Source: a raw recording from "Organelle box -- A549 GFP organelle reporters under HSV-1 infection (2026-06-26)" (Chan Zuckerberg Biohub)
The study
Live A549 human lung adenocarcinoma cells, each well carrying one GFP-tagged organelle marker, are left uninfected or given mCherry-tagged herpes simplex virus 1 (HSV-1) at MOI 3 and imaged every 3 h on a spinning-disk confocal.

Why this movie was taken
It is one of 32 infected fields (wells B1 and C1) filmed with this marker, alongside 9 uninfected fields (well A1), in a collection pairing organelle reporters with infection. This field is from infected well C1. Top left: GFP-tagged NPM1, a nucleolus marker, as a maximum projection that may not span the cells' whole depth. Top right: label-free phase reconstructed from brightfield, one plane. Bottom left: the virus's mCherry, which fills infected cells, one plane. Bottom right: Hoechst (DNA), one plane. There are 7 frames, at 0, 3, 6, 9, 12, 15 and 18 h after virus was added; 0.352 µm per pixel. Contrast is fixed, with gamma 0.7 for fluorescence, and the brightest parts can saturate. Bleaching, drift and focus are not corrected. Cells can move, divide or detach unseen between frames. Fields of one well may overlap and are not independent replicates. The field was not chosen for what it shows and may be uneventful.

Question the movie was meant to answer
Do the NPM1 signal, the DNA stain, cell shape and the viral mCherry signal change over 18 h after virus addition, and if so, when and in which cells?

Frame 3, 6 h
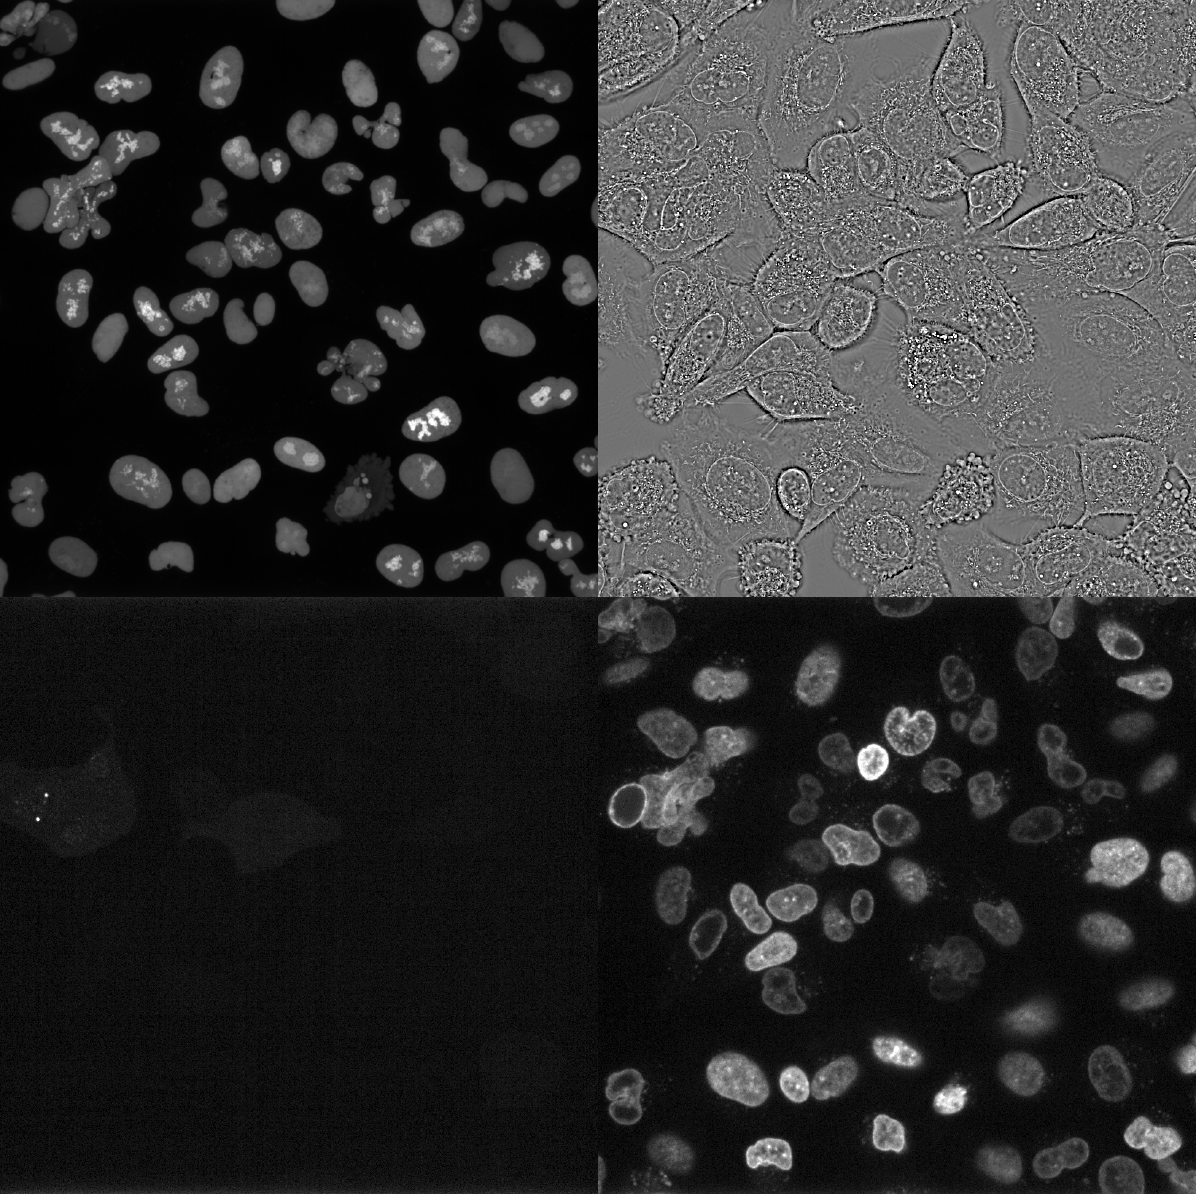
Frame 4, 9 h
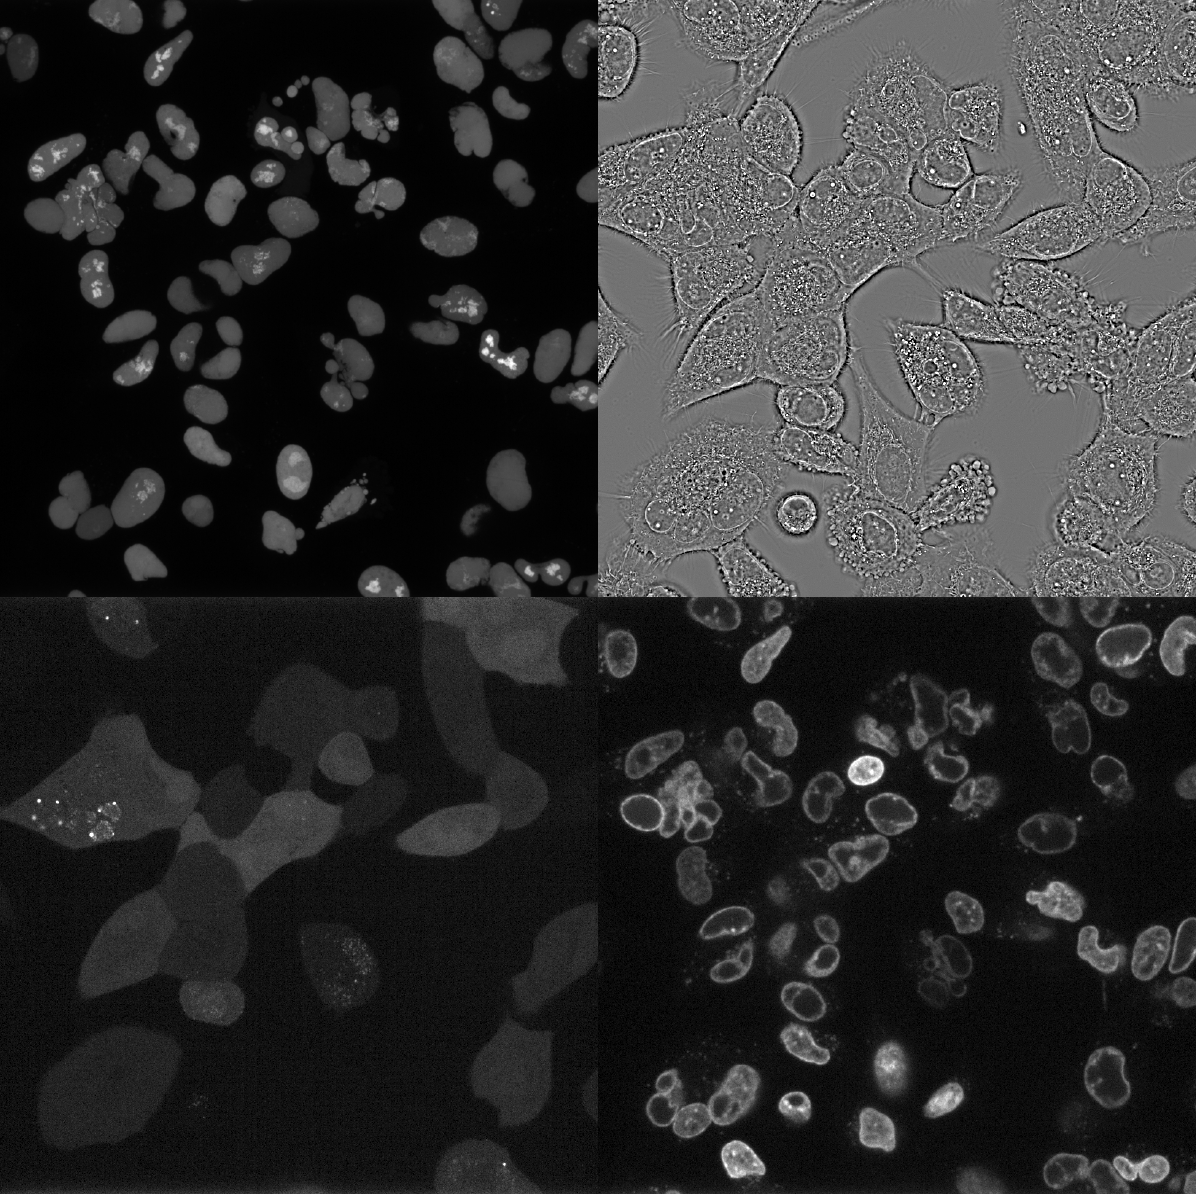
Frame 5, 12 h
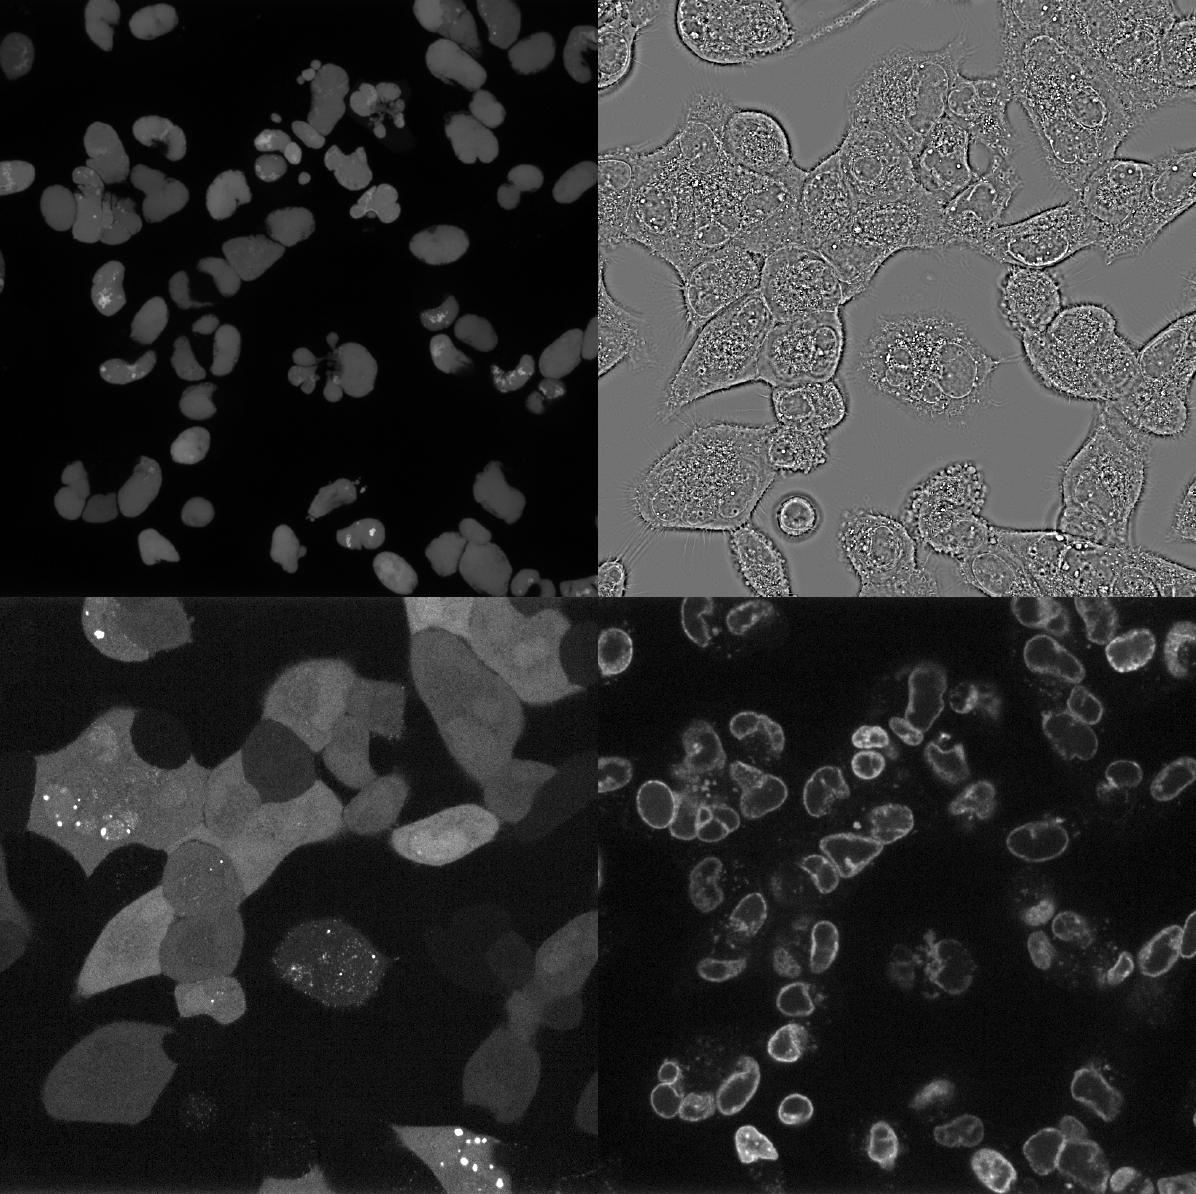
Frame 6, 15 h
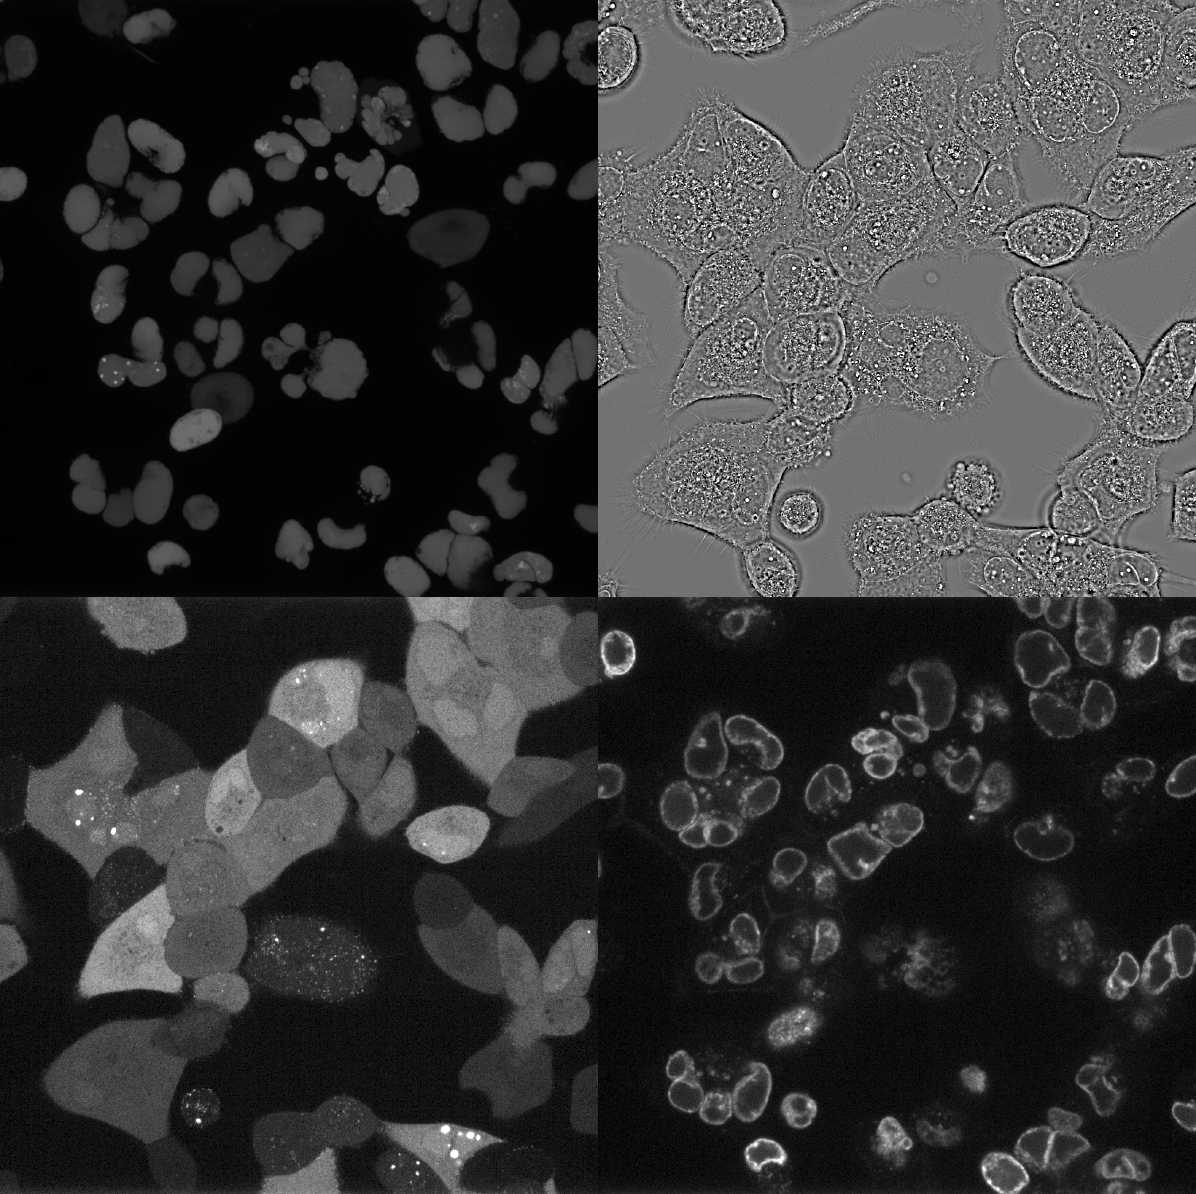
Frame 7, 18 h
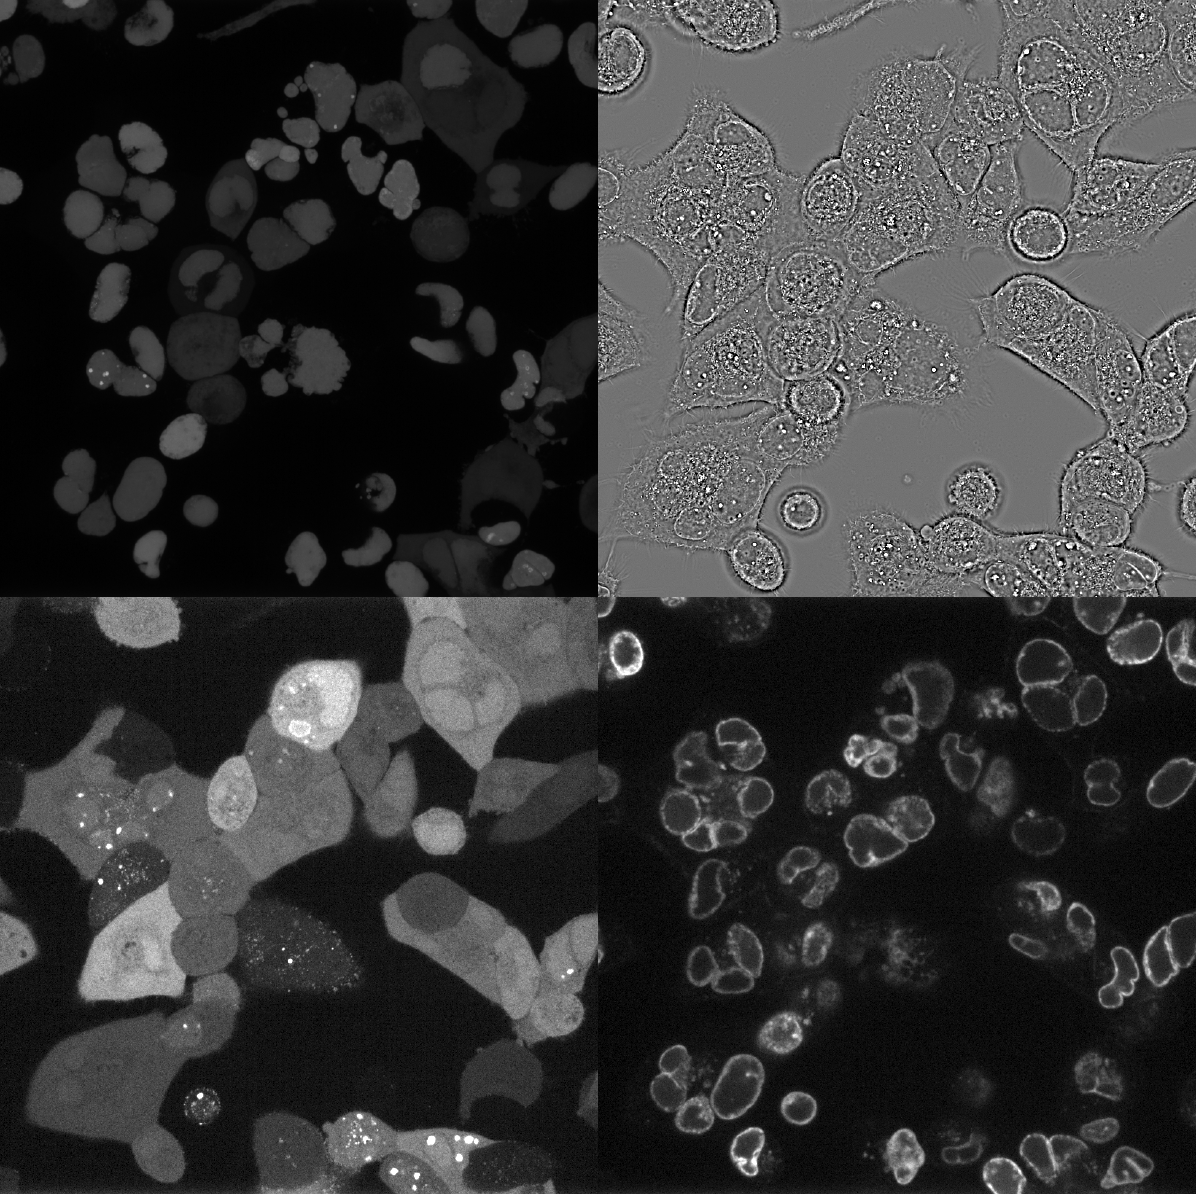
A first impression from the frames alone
One nucleus keeps NPM1 while its sister nuclei in the same cytoplasm lose it, and mCherry still sets the nuclei apart from the cytoplasm. Seen: at 15 h this cell's nuclei hold NPM1. At 18 h NPM1 fills the cytoplasm, two nuclei match it and the third stays clearly brighter, with Hoechst rims still present. In the mCherry panel the nuclei stay outlined against the cytoplasm from 12 to 18 h, so mCherry has not become even across the cell. Known: nuclei in one cell share import factors, energy supply and cytoplasmic signals, so a cell-wide import block should affect them alike. Inference: each envelope fails on its own, and material that remains nuclear is bound or too large to leave. If the mCherry is a fusion to a viral protein, binding inside the nucleus would explain why its contrast outlasts the NPM1 contrast. The single mCherry plane and the NPM1 projection are not equivalent, which limits the comparison.

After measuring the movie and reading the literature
One nucleus leaks less in a virus-fused cell
In one herpes-infected cell, probably formed by fusion, two nuclei lost their excess of NPM1 protein over the shared cytoplasm within 3 hours while the third still held about 2.6 times as much as they did, although it had also dimmed.

The tests that would show envelope failure (raw z-stack, NLS reporter, rupture marker, FRAP, minute-scale imaging) could not be run, and the count goes against a general rule: 1 of 6 measured multinucleate NPM1-leaking cells has clearly unequal nuclei.

In that one cell the observation holds. At 15 h its three nuclei have similar NPM1 (45.7, 41.8, 38.9) and the cytoplasm almost none. At 18 h the cytoplasm is filled (about 12.5), two nuclei no longer exceed it (N/C 0.88 and 0.89), and the top nucleus stands at 2.34. All three Hoechst rims lie in one plane inside one mCherry and phase outline. The projection can hide how low the emptied nuclei are, but is unlikely to create the bright one, whose outline follows its single-plane Hoechst rim.

Two corrections matter. First, the bright nucleus has not simply kept its NPM1: it fell to 0.64 of its 15 h value, below all 23 of 23 tracked intact nuclei (median 0.93, lowest 0.72). It may have been caught part-way, or leak more slowly. Second, the mCherry contrast does not show binding. It was about 1.1 before the leak and 1.15 after, identical in the emptied and retaining nuclei. Free mCherry excluded by organelles in one plane would do this.

The cell is probably a syncytium. Phase at 6 h suggests separate cells for the top and lower nuclei; by 9 h they share a cytoplasm, and a small mCherry-negative neighbour seems to have joined by 12 h. The 3 h gaps make this inference.

The other five leaking cells, four in this field and one in C_1_5, have nuclei within 26% of each other, against 2.6-fold here. That favours a trigger shared within the cell, but weakly: three are early leaks in which a difference may not yet show, one of these may be a single bilobed nucleus, and the other two have doubtful patches. Against separate failure also stand the bright nucleus's own dimming and the lack of a rim difference for N3. A slight withdrawal of its NPM1 from the rim leaves binding inside it open.

Cytoplasmic NPM1 late in infection recurs in 3 of 3 other infected movies. The one uninfected movie also has such cells, mostly with bright nucleoli.

The nearest paper opened shows pore dilation and envelope impairment late in HSV-1 infection in fixed cells. What is left as new is one live example of unequal NPM1 loss within one cytoplasm. Its mechanism is untested.

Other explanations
1. Cell-wide trigger or import failure with passive leak, N1 merely slower (about 25%). For: N1 also dims, does not gain NPM1 although surrounded by it; 5 of 6 leaking cells have similar nuclei. Against: N2 and N3 are fully equal with the cytoplasm while N1, of similar size to N2 (rim radius 25 and 21 px at 15 h), is not.
2. Equal permeability, NPM1 bound or held inside N1 (about 15%). For: N1's NPM1 edge moves from 0.5 px outside to 1 px inside the Hoechst rim, and its half-level area falls 22%. Against: intact nuclei show a 0.5 px inward offset, the area threshold changes with the cytoplasmic level, and the interior is uniform (CV 0.022). Not excluded without FRAP.
3. N1 belongs to an overlapping cell, or bright material is stacked on it (about 3%). Against: common Hoechst plane and one mCherry outline.
4. Fusion between 15 and 18 h of an already leaky cell with an intact one (about 2%). Against: equal mCherry from 12 h, no cytoplasmic NPM1 at 15 h.
5. Mitosis. Against: marginalised chromatin and Hoechst rims persist.

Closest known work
Nearest opened: PMC6584977 (passages). Fixed-cell electron and super-resolution microscopy of HSV-1 infected Vero cells shows dilated pores and impaired nuclear envelope late in infection, and cites earlier envelope breakdown reports (HSV-1, Maric 2014; pseudorabies mutants, Klupp 2011, Grimm 2012; not opened). Same: late barrier failure in HSV-1. Left as new: one live example of unequal NPM1 loss among nuclei sharing a cytoplasm.
PMC10535440 (opened, passages): UL24 disperses B23/NPM1 from nucleoli; UL24 mutants form syncytia. Differs: no leak per nucleus.
PMC8605325 (opened, only abstract text returned): micronuclei rupture at times depending on their chromosome content, a precedent for nuclear compartments failing separately. Differs: micronuclei, no virus.
PMC8530504 (abstract only): SARS-CoV-2 syncytia form micronuclei that recruit cGAS. Differs: virus, no comparison of whole nuclei.
PMC4962089 (abstract only): stochastic ruptures in lamin-deficient cells.
No report of sister nuclei in an HSV-1 syncytium leaking unequally was found, but the search covers open titles and abstracts only, and the last search was refused by the limit.

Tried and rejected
Overlap of two cells: unlikely from the common mCherry, phase and Hoechst outlines. Bleaching or focus: rejected with 23 tracked nuclei. mCherry retention as evidence of binding: rejected, equal in emptied and retaining nuclei. Chromatin rim as predictor: N2 fits, N3 does not. NPM1 conservation (sum 198,650 at 15 h, 149,066 at 18 h): not used, because a maximum projection does not conserve mass. An automatic plateau search for leaking cells gave candidates only and also picked dim intact nuclei; it is not a count, and the six cells measured were picked by eye. Some patches in a check fell outside their cells (cell C cytoplasm, cells G and H, B c2), so those N/C values are not used; B and C were remeasured in a check, where C's cytoplasm stayed inconsistent. The first script failed on an import.

